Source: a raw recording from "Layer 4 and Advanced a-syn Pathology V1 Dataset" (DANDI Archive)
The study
Alpha-synuclein preformed fibrils, which seed Lewy-like aggregates, were injected into mouse primary visual cortex (V1), and neuronal calcium was imaged there in vivo: 3-6 months later in Scnn1a-Cre:GCaMP8s mice (layer 4), and at an advanced stage in Thy1-jRGECO1a mice.

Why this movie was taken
It is one of many runs collected to follow V1 activity, here a spontaneous activity run in live mouse 1388, 3 months after injection. Whether this mouse got fibrils or was a control is not stated. Two-photon imaging of GCaMP8s, targeted mainly to layer 4 excitatory neurons; it brightens when they fire and does not label aggregates. Left: fluorescence, fixed contrast. Right: same field, dF/F above each pixel's 30th percentile in this clip, 0% (black) to +98% (white); decreases are not shown, fine speckle is noise, embossed edges are tissue motion. The clip is 59.6 s, 150 frames about 0.4 s apart, each averaging 4 raw frames (10 Hz), so brief events are blurred. It is an excerpt (raw frames 2146-2745 of 3000), rigidly aligned and smoothed; bleaching is uncorrected. Scale, depth and whether the mouse was awake are not given; the view may be rotated or mirrored.

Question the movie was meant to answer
Which cells, if any, change in fluorescence during this spontaneous run, when, where, and are any changes shared between cells?

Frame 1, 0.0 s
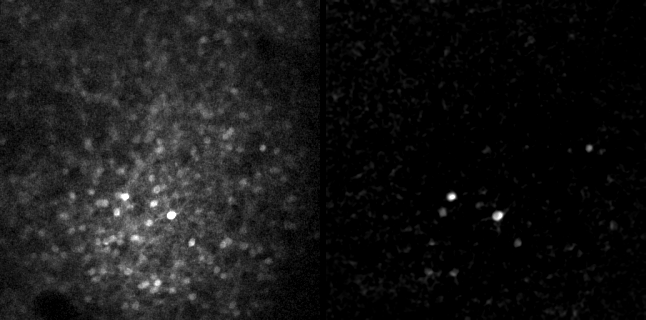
This is a population of mostly excitatory layer 4 neurons in the visual cortex of a live mouse, each soma reporting its own spiking through GCaMP8s. When such a cell fires, calcium enters through voltage-gated channels, binds the sensor and brightens it; pumps and buffers then clear the calcium over a fraction of a second to seconds. Layer 4 normally receives thalamic input and passes it to the upper layers, but with no stimulus set, firing here would reflect ongoing thalamic drive, recurrent excitation and brain state. The run asks who fires, when, and whether neighbours fire together. Fibril-seeded synuclein could alter that, but this mouse's treatment is unknown and aggregates are invisible here.

At the start, activity is sparse. Dozens of somata are visible at resting fluorescence, densest in one part of the field, yet only two neurons are strongly above their own baseline. One of them also shows thin processes leaving the soma, probably proximal dendrites sharing its calcium rise. A more distant cell and a few near the pair are weakly elevated. Because the clip opens mid-run, these cells may already be decaying from earlier firing, so their onsets, and any synchrony between them, cannot be judged yet.

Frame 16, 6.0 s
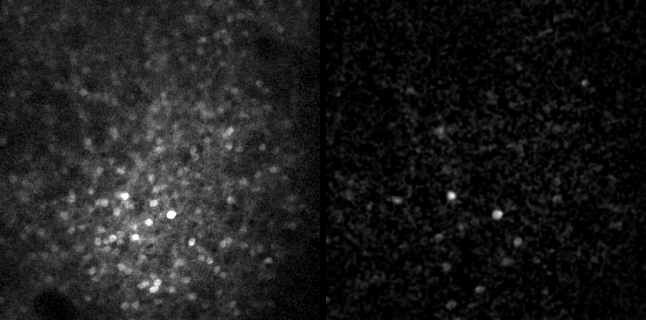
A third neuron fires strongly just after the start. It lies close to the left-hand member of the original pair, is at rest at 0.0 s, and is strongly elevated by 0.8 s. It then fades through 4.8 s and is nearly lost in the noise by 6.0 s. This fast rise and slow fall fits a burst of spikes followed by calcium clearance, perhaps stretched by a few later spikes. A few other cells, near and far, brighten weakly at 0.8 s and mostly fade by 2.0 s. That hints at a brief shared input, but most of the population stays quiet and each frame blurs 0.4 s.

The original pair behaves differently, staying elevated throughout. The left cell loses only about a quarter of its rise by 6.0 s, and the central one about two fifths, unevenly. GCaMP8s usually decays well within a second after isolated spikes, so simple decay from earlier firing, as I suggested, is unlikely. Both cells are probably still firing repeatedly, the central one at a falling rate, though impaired calcium clearance is possible. The processes seen at the central soma fade, consistent with its lower calcium.

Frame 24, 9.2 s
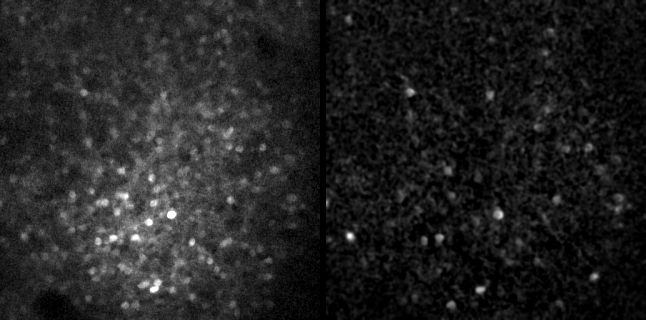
The active set turns over and widens, with cells joining in staggered order on top of a field-wide rise in diffuse signal. Between somata, fluorescence steps up by about 4% at 7.2 s and is high again at 8.8–9.2 s, probably neuropil activity, and more weakly elevated somata can be counted at the same times. By 7.2 s a cell at the far left margin is strongly elevated, and it stays so through 9.2 s, suggesting repeated spiking. Two neurons on the opposite side and one in the dense cluster also brighten by 7.2 s; the opposite pair then partly dims while the cluster cell stays moderately elevated. With the diffuse rise, this points toward shared thalamic or brain-state drive, though coarse timing leaves coincidence possible. Other cells join later, including one low in the cluster that strengthens by 8.0 s and a distant one by 8.8 s.

The original pair separates: by 9.2 s the left neuron is down to about a third of its starting rise, while its partner stays well elevated. The slow fade probably means its firing tapered off, and shows its calcium can clear. The pair's earlier overlap therefore need not mean they share a driver.

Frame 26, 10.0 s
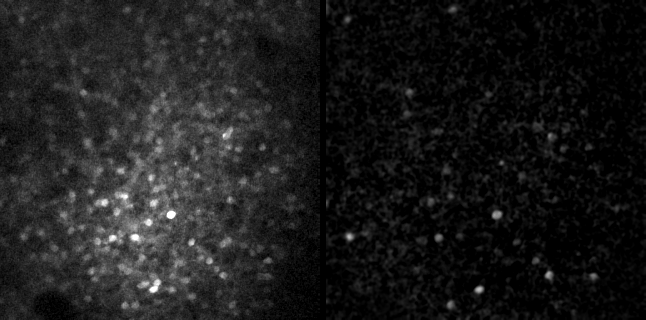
The active set keeps turning over, now with a general fall in calcium across the field. Several neurons outside the dense cluster that are elevated at 9.2 s dim by 9.6 s and are weak by 10.0 s, including one with a thin process beside its soma, probably a dendrite. Diffuse signal between somata also drops, which may mean that shared neuropil activity is ebbing. A slight tissue shift could contribute, so this is not firm evidence of a population-wide drop.

Against that fall, three separated neurons rise: one near the edge of the cluster is faint at 9.6 s and clearly elevated at 10.0 s, one at the far top margin does the same more weakly, and another on the right appears only at 10.0 s. Their similar timing allows a shared input, but does not show one. The far left neuron dims slightly, while the bright central neuron and the one low in the cluster stay elevated, probably through continued spiking.

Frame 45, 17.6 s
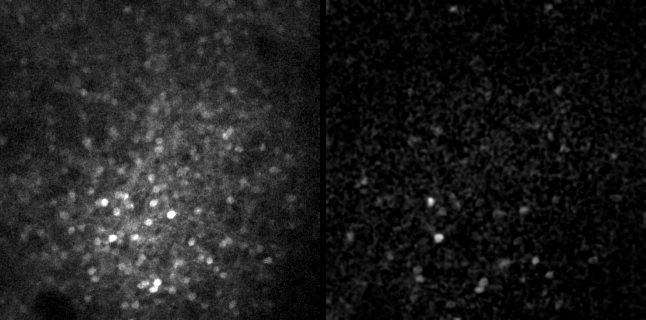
The active set shifts to neurons within the dense cluster, after a sudden fall in activity across the field. Several scattered cells and diffuse signal brighten at 11.2–11.6 s. Then, between 12.4 and 13.2 s, signal between somata drops by about 11% everywhere and the number of elevated somata falls from over 20 to fewer than 10. The tissue is nearly still as this begins, so a shared ebb in cortical activity is likely, though a depth shift is not excluded. Signal recovers by 14.0 s, dips again around 15.2 s and returns by about 17 s. The original pair both end near baseline by 12.8 s, which weakens the idea of impaired calcium clearance. The far left neuron also declines but lingers weakly through 17.6 s.

Three cluster cells take the lead at different times. One is weak at 13.6 s, bright at 15.2 s, lower at 16.0–16.4 s and bright again at 17.6 s, probably separate spike bursts. The cell low in the cluster does nearly the opposite, dipping at 15.2 s and rebounding at 16.4 s. A third becomes strong only from 16.4 s. These alternations argue against one common input simply driving all three together.

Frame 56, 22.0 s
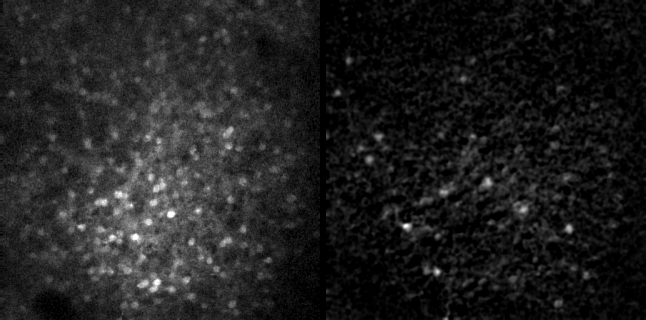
Activity passes from two leading cluster neurons to a scattered set of cells. The lower of the two strengthens through 19.2 s while the upper holds steady, then both fall by 20.0 s and are down to about a third of their peaks by 21.2 s. Their joint decline could mean a shared drive was withdrawn, but their rises were not matched.

Other neurons follow their own timing. One on the right stays moderately elevated throughout. One below it is weakly active, then jumps at 19.6 s to become the brightest cell in the field, is still strong at 20.0 s and falls to about a third by 21.2 s, a clear short burst. A low cluster cell appears at 20.0 s and persists, suggesting repeated spiking.

Diffuse signal drops at 20.4 s, then returns as several separated cells brighten at 21.2–22.0 s, including one at the cluster's left edge by 22.0 s. That could be a shared input, but embossed texture shows the tissue moving, so a focus shift may explain part of it. The pair's decline began before that texture was obvious, so reduced firing remains likely there.

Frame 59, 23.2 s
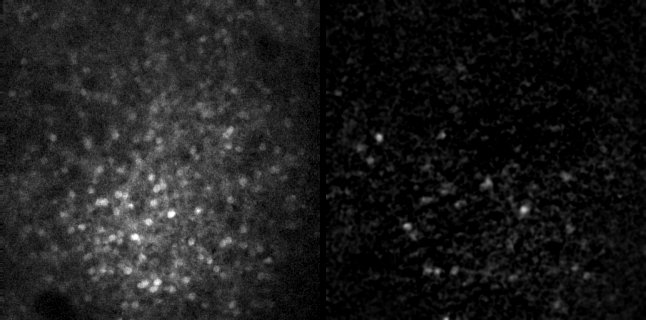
Activity turns over again, with brief, staggered firing in a few small local groups while most of the layer stays quiet. Low in the cluster, one neuron is already elevated at 22.0 s, its immediate neighbour strengthens by 22.4 s, and a third beside them peaks at 22.8 s. All three are weaker by 23.2 s. Their overlap could reflect local recurrent excitation or a common input, but staggered onsets in one short episode cannot separate these from coincidence.

The neuron at the cluster's left edge fades steadily from 22.0 s, and a cell well to the right of the cluster loses about half its rise by 23.2 s, probably as firing slows and calcium clears. Meanwhile the moderately active neuron on the right persists, and a cell left of the cluster, weak at 22.4 s, rises through 23.2 s as the one just below it fades.

Embossed texture eases at 22.8 s, when the three low neurons are all clearly elevated, so tissue motion alone does not explain their brightening. It partly returns at 23.2 s, which makes the weakest changes then less certain.

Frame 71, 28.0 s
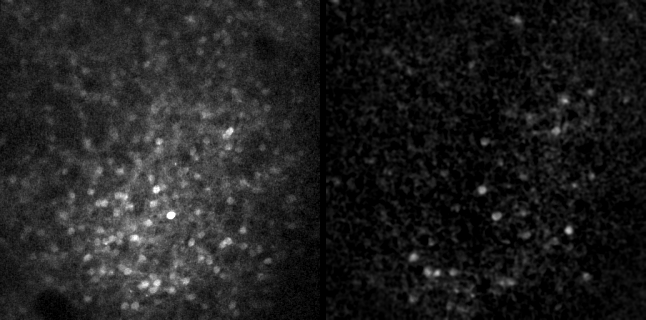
Activity now splits between a low group that keeps firing and a new set of neurons that join one after another. The three neighbours low in the cluster remain above baseline throughout, so calling theirs a single short episode was wrong. The right-hand cell peaks at 24.0 s and the left two strengthen at 28.0 s, which suggests repeated, unevenly timed bursts. A shared local drive is possible, but each cell weights it differently or adds its own.

The long-active neuron on the right fades by about 25 s, probably as its spiking stops. The central neuron that was elevated at the start of the clip becomes active again by 25.6 s, after more than ten seconds near baseline, then falls to about a third of that peak by 27.6 s. A crescent edge means tissue motion exaggerates its onset. The cell well to the right of the cluster also recovers at 25.2–25.6 s and stays moderately elevated. The central neuron's upper-left neighbour builds through 28.0 s, as does one beside the low group.

Diffuse signal falls across the field at 26.0–26.4 s and returns by 28.0 s, when a few upper-right somata brighten. Shared neuropil input or motion could explain this.

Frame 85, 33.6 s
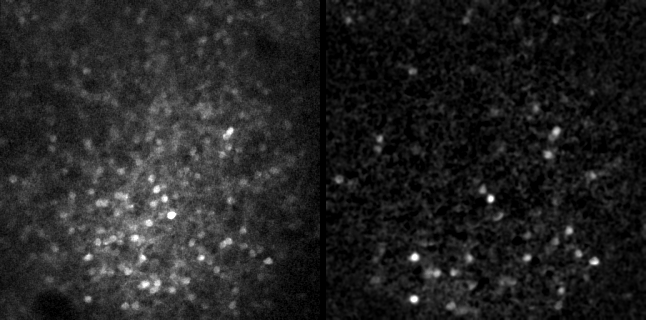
Recruitment now widens in steps, with a few neurons firing hard and more joining late. A neuron at the upper right bursts first: moderately elevated at 28.0 s, it is near its peak by 28.4–28.8 s, then fades over about 3 s. That slow fall probably includes tapering spiking. In the cluster, the central neuron dims by 30.0 s while a cell just above it climbs to a strong plateau from 30.4 s, suggesting sustained firing. Two cells at the cluster's lower left also intensify, the upper by 30.4–30.8 s and the lower more gradually, by 31.6 s.

Diffuse signal climbs over the same period, highest near 31.6 s, and the elevated somata rise from about 15 to about 35 of some 300 visible. This broad, slow widening fits a shared rise in drive or arousal, on which each cell adds its own timing. At 32.8 s the upper-right neuron rebounds together with an immediate neighbour and a cell just below, while the plateau cell's upper-left neighbour rebounds and a far-right cell strengthens. Streaky motion texture at that moment probably exaggerates this near-coincidence, but most of these cells stay elevated at 33.6 s, supporting real firing. Most of the layer remains quiet.

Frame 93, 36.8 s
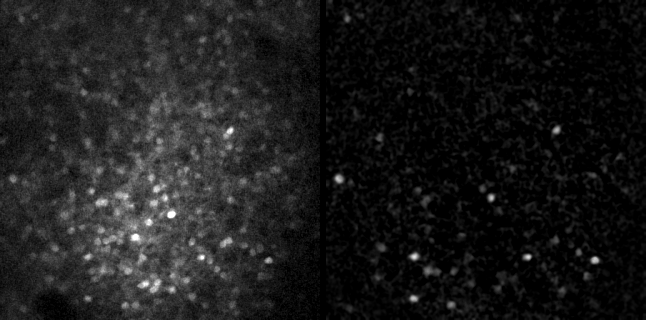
The broad recruitment ends as its members follow separate time courses. Of the cells that rose near 32.8 s, the one below the upper-right neuron fades by about 35 s, while the upper-right neuron dims but persists and the far-right cell peaks near 34.8 s and stays strong. Each cell therefore adds its own drive to any common input.

The plateau cell stays strong until 35.6 s, then falls through 36.8 s, and the two lower-left cells follow, probably as spiking slows; all three remain above baseline. Against that decline, a neuron at the far left margin builds and is strong by 36.0–36.4 s. It lies well above the far left cell that was active near 7–9 s, so it is a different neuron newly recruited. A cell at the cluster's lower right fades by 35.2 s, then jumps by 36.0–36.4 s, fitting a fresh burst.

At 36.8 s diffuse signal drops and many weakly elevated somata fade with it, leaving about 23 elevated where there were about 36. A shared ebb in drive would explain this, though a slight tissue shift at that frame may contribute.

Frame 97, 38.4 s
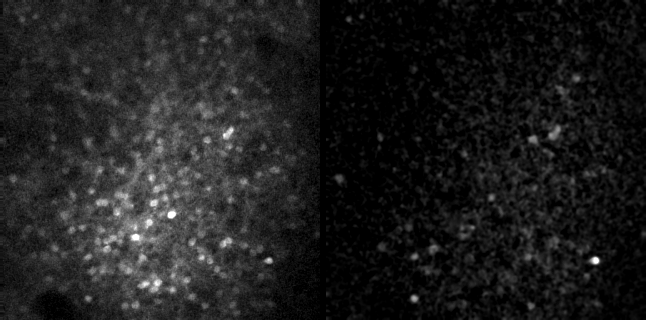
Most of the active set winds down while one neuron holds its activity. The far-left neuron fades steadily and is faint by 38.4 s. The cluster's lower-right cell also declines from 36.8 s and is weak by 38.4 s, supporting the idea of a short burst followed by calcium clearance. The plateau cell weakens unevenly. A mid-cluster neuron rises at 37.2 s, peaks by 37.6 s and is mostly gone by 38.4 s, a brief event probably from a few spikes. Against this, the far-right cell, somewhat below its earlier peak at 36.8–38.0 s, rebounds at 38.4 s and is then the strongest in the field, so it probably keeps spiking and adds a fresh burst. Of the lower-left pair, the lower cell outlasts the upper.

At 38.4 s the upper-right neuron's immediate neighbour brightens again, as at 32.8 s, with another cell beside them and a few weaker ones above. This repeat hints at local shared input. Diffuse signal rises on the same side, however, so neuropil activity or a focus shift could contribute, and one frame cannot settle it.

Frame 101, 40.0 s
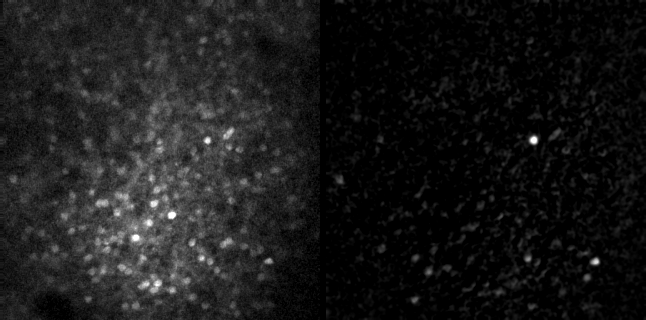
One neuron beside the upper-right pair now fires strongly while its neighbours go quiet. It is weak at 38.4 s, jumps by 38.8 s and stays near its peak through 40.0 s. A plateau this long suggests a burst with continued spiking, since GCaMP8s would normally fade noticeably after only a few spikes. The pair beside it fades over the same period, so the local shared input I suggested at 38.4 s was at most a brief trigger, with each cell then following its own drive.

The cell at the cluster's lower right and one higher on the right also brighten at 38.8 s. The higher one soon fades, while the lower-right cell weakens but remains detectable. The far-right neuron dims slightly yet stays strong, probably still spiking, and a cell just below it emerges by 40.0 s. The lower cell of the lower-left pair wanes.

Diffuse signal drops while the two strongest somata persist, so their activity is not simply neuropil signal. Streaky motion texture at 40.0 s makes the faintest changes uncertain.

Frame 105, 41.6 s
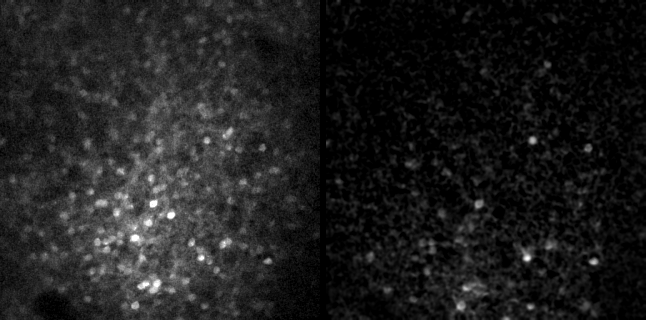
Firing passes from the upper-right neuron to cells lower in the layer, and several separated cells join late. The upper-right neuron looks steady in dF/F until 41.2 s, then drops by 41.6 s. It already seems to fade in raw fluorescence, however, and the display clips at 98%, so its plateau may hide a decline, making my earlier case for continued spiking less secure.

The cell at the cluster's lower right strengthens from 40.0 s to become the brightest, suggesting repeated spiking. A diffuse patch above it at 40.8–41.2 s gives way to a short extension from the soma at 41.6 s, possibly a dendrite or active neuropil. A neighbour to its right also brightens by 40.8 s, so they may share local input. The far-right neuron wanes but persists, while the one below it fades.

Diffuse signal rises from 41.2 s, mainly in the lower field. At 41.6 s a resting-bright cluster neuron, low-cluster cells and distant upper cells brighten, consistent with shared drive, though a focus shift could contribute.

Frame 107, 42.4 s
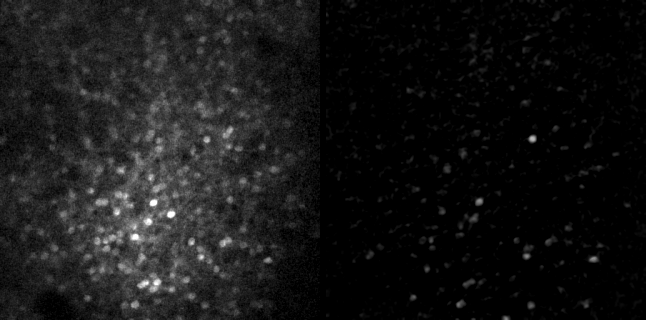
Firing narrows again as the apparent late recruitment fades almost at once. The cell at the cluster's lower right dims at 42.0 s and again by 42.4 s, probably as its burst ends and calcium clears. What I called a short extension from its soma, possibly a dendrite, now looks like a separate rounded patch above it, so it may be a neighbouring cell.

The neuron beside the upper-right pair instead brightens slightly at 42.0 s and is the strongest at 42.4 s. Its drop at 41.6 s was therefore only partial, and a few more spikes probably sustain it. The resting-bright cluster neuron and the far-right cell also persist, while low-cluster cells weaken.

Diffuse signal collapses at 42.4 s as the somata shift slightly. Shared neuropil activity may have ebbed, but a focus change could do the same, so the case for a shared drive at 41.6 s weakens.

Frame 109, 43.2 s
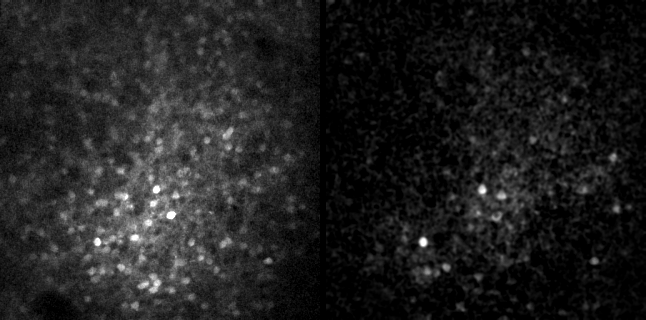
The field recovers abruptly from its 42.4 s low, and two separated neurons in the dense cluster fire almost together as it does. One lies at the cluster's left edge and the other near its top. Both are weak at 42.8 s and strong by 43.2 s, and both also jump in raw fluorescence, so these are probably real spike bursts. A neighbour of the upper cell brightens too, as do two cells below the left-edge neuron and two at the right margin. In all, the elevated somata more than double between 42.8 and 43.2 s, to about 30 of some 300.

The neuron beside the upper-right pair drops sharply by 42.8 s, and the resting-bright cluster neuron and lower-right cell fade too, probably as firing stops and calcium clears.

Diffuse signal returns around the cluster at 42.8 s, before the two somata peak, and then spreads over the field. Rising shared input recruiting many cells would fit. A crescent, then a ring, around the central neuron points to some tissue shift, but the shift is small between 42.8 and 43.2 s, so sideways movement is unlikely to explain the whole rise; a change in depth remains possible.

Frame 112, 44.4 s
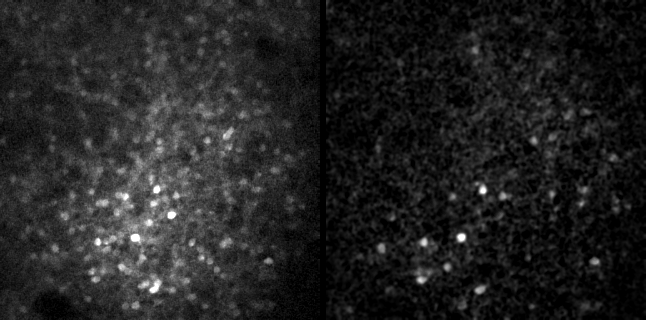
Firing spreads to a third neuron in the dense cluster while activity across the field stays raised, and the two that burst together at 43.2 s now separate. The newcomer lies between them. It is clearly elevated at 43.6 s, very strong by 44.0 s and still so at 44.4 s, and it also brightens in raw fluorescence, so a spike burst lasting several tenths of a second is likely. Its position matches the mid-cluster neuron that flickered at 37.6 s. The left-edge neuron holds through 44.0 s and then falls clearly, probably as its spiking slows and calcium clears, while the upper cell stays strong. A common input may have started the first two, but each outlasts it differently.

The upper cell's neighbour peaks at 44.0 s and dims. A low-cluster cell and one left of the cluster, both faint at 44.0 s, are clearer by 44.4 s, and one below the left-edge neuron strengthens.

Diffuse signal peaks at 43.6 s and eases around the cluster, but over the whole field it stays well above its 42.8 s level, and about 30 somata remain elevated. With little tissue movement here, a sustained shared drive is the simpler reading, with the strongest bursts adding each cell's own input.

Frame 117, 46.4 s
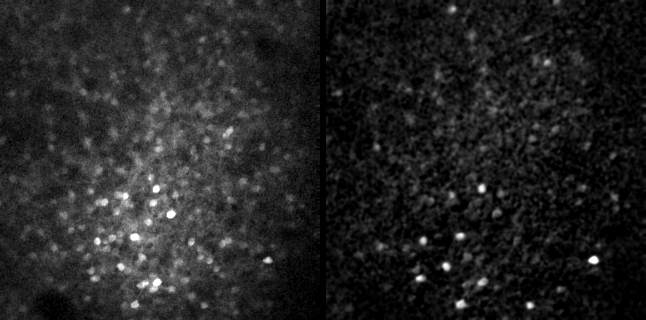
Recruitment becomes much wider: strong bursts continue in the dense cluster, cells at the margins join, and the somata elevated above their own surroundings rise from about 30 to about 40 of some 300. Many brighten while few dim, which a change of focus alone would not readily produce. A shared rise in drive, from thalamus, recurrent excitation or arousal, is likely.

Within it, individual cells keep their own timing. The far-right cell, which led at 38.4 s and is weak at 44.4 s, jumps by 44.8 s and stays very bright through 46.4 s, so it is probably spiking repeatedly again. The left-edge neuron rebounds by 45.2 s and then eases, so its earlier fall was a pause or slowing of firing. The third cluster neuron does the reverse, fading unevenly from its 44.4 s level, while the upper cell dips slightly and persists. Of two cells below the left-edge neuron, one peaks at 44.8 s and the other climbs through 46.4 s. Two cells at the bottom strengthen at 46.4 s, after one at the far top, already clear by 46.0 s. Embossed texture at 44.8–46.0 s, including a crescent on the central neuron, makes single weak changes uncertain.

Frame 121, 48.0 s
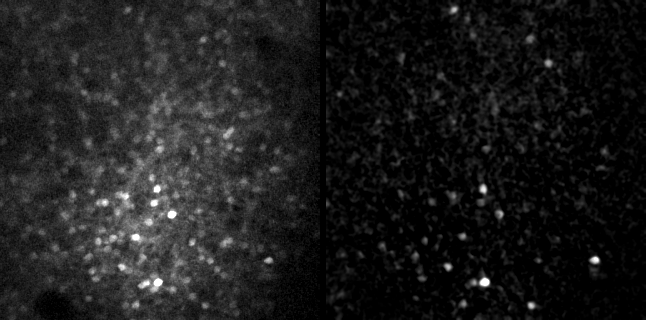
The broad recruitment peaks at 47.2 s and then collapses, while one low-cluster neuron takes the lead. Around 50 of some 300 visible somata are elevated at 47.2 s, when signal between cells is also highest, and about half as many remain at 48.0 s. So many cells falling with the neuropil signal suggests a shared drive switching off, although a slight tissue shift at 48.0 s could add to it.

The low-cluster cell is only moderately elevated at 46.4 s, jumps by 46.8 s and remains the strongest through 48.0 s, so it outlasts that drive and is probably firing repeatedly; display clipping could hide changes at its peak. A thin process above its soma is clearest at 47.2 s, possibly a dendrite sharing the calcium rise, though motion texture could mimic it. Its immediate left neighbour brightens only weakly.

The left-edge neuron, the third cluster neuron and the lower-left neuron fade, as expected when spiking tapers. The upper cell and the far-right cell stay strong. Just below the upper cell, the neuron that brightened near 41.6–42.0 s appears again at 46.8 s, peaks near 47.2 s and wanes, a short burst. Two cells near the top of the field also peak at 47.2 s.

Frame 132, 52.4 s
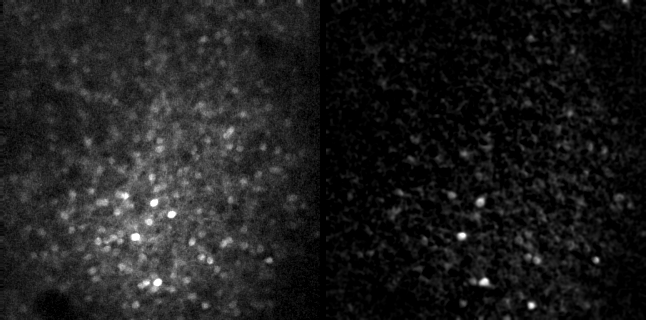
Firing passes from the low-cluster neuron to others, while the neuron near the cluster's top falls silent. That upper cell drops sharply by 48.8 s and is near baseline by about 50 s, fast enough to suggest its spiking simply stopped and calcium cleared. The low-cluster neuron instead stays strong through 49.6 s and then wanes over several seconds while remaining elevated, probably because its firing slows. The far-right cell also fades, but the one at the bottom persists.

Up and left of the low-cluster neuron, a resting-bright cell rises at 49.2–49.6 s, dips at 50.0–50.8 s and is strong again by 51.6–52.4 s. By position it is the third cluster neuron of 44 s, firing again. The neuron below the upper cell, after lingering weakly, brightens again by 52.4 s. To the right, one cell peaks near 50.8 s and fades as its immediate neighbour appears at 52.4 s, so the two need not share timing.

Diffuse signal nearly vanishes at 50.4–50.8 s and returns with motion texture. Neuropil or focus shift may therefore exaggerate the late rises, but the strongest somata persist through the low.

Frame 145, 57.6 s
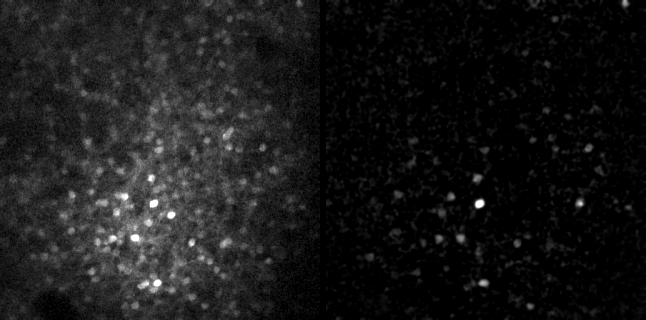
Firing passes to the neuron just below the now-silent upper cell. It strengthens from 53.2 s, is very strong by 54.0 s and stays so through 57.6 s, as its raw fluorescence also shows. Spiking is probably repeated, though display clipping could hide changes at the peak. A cell directly above it brightens unevenly, most clearly at 56.0 s and 57.2 s, so any local input is not shared equally.

The resting-bright neuron to its lower left does the opposite, fading through 53.6 s to a moderate level and declining further. It rebounds at 56.8 s, amid streaky motion texture, but is still up at 57.2 s when the tissue is steady again, so a short real burst is likely. The low-cluster neuron persists until 56.8 s and then dims, while the bottom cell fades after 53.2 s, probably as its spiking tapers.

At the upper right, two cells become clear by 56.0 s and then weaken. Another farther down that side flickers at 53.2 s and brightens again at 57.6 s, probably separate bursts. Diffuse signal is low by then, so this last rise and the leading neuron's activity are not simply neuropil.

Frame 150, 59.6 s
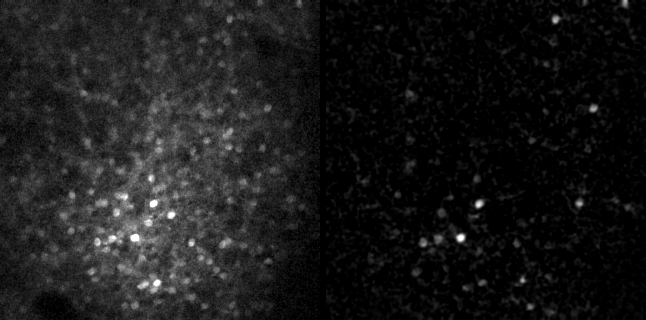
Activity across the field ebbs and then recovers as firing passes from the neuron below the silent upper cell to the resting-bright neuron at its lower left. Signal between somata falls by about 10% to its second lowest level at 58.0 s and returns by 58.8 s, with the tissue nearly still, which favours a brief shared lull in cortical activity over sideways movement. The leading neuron keeps firing through it, dims by 58.8 s and remains elevated to the end, probably as its spiking slows. The resting-bright neuron is weak at 58.0–58.4 s, jumps by 58.8 s with the recovery and stays strong through 59.6 s, a fresh burst. Two neighbours to its left brighten at 59.2–59.6 s, after it, so local excitation or common input is possible. A distant upper-right neuron also jumps at 58.8 s, peaks at 59.2 s and fades, while one near the top builds to 59.6 s.

Across the clip, a small, changing set of layer 4 cells fires in strong, staggered bursts. Beneath these, many somata and the neuropil rise and fall weakly together, most widely at about 45–47.6 s. Part of the activity therefore appears shared across the field, though its source is not shown.

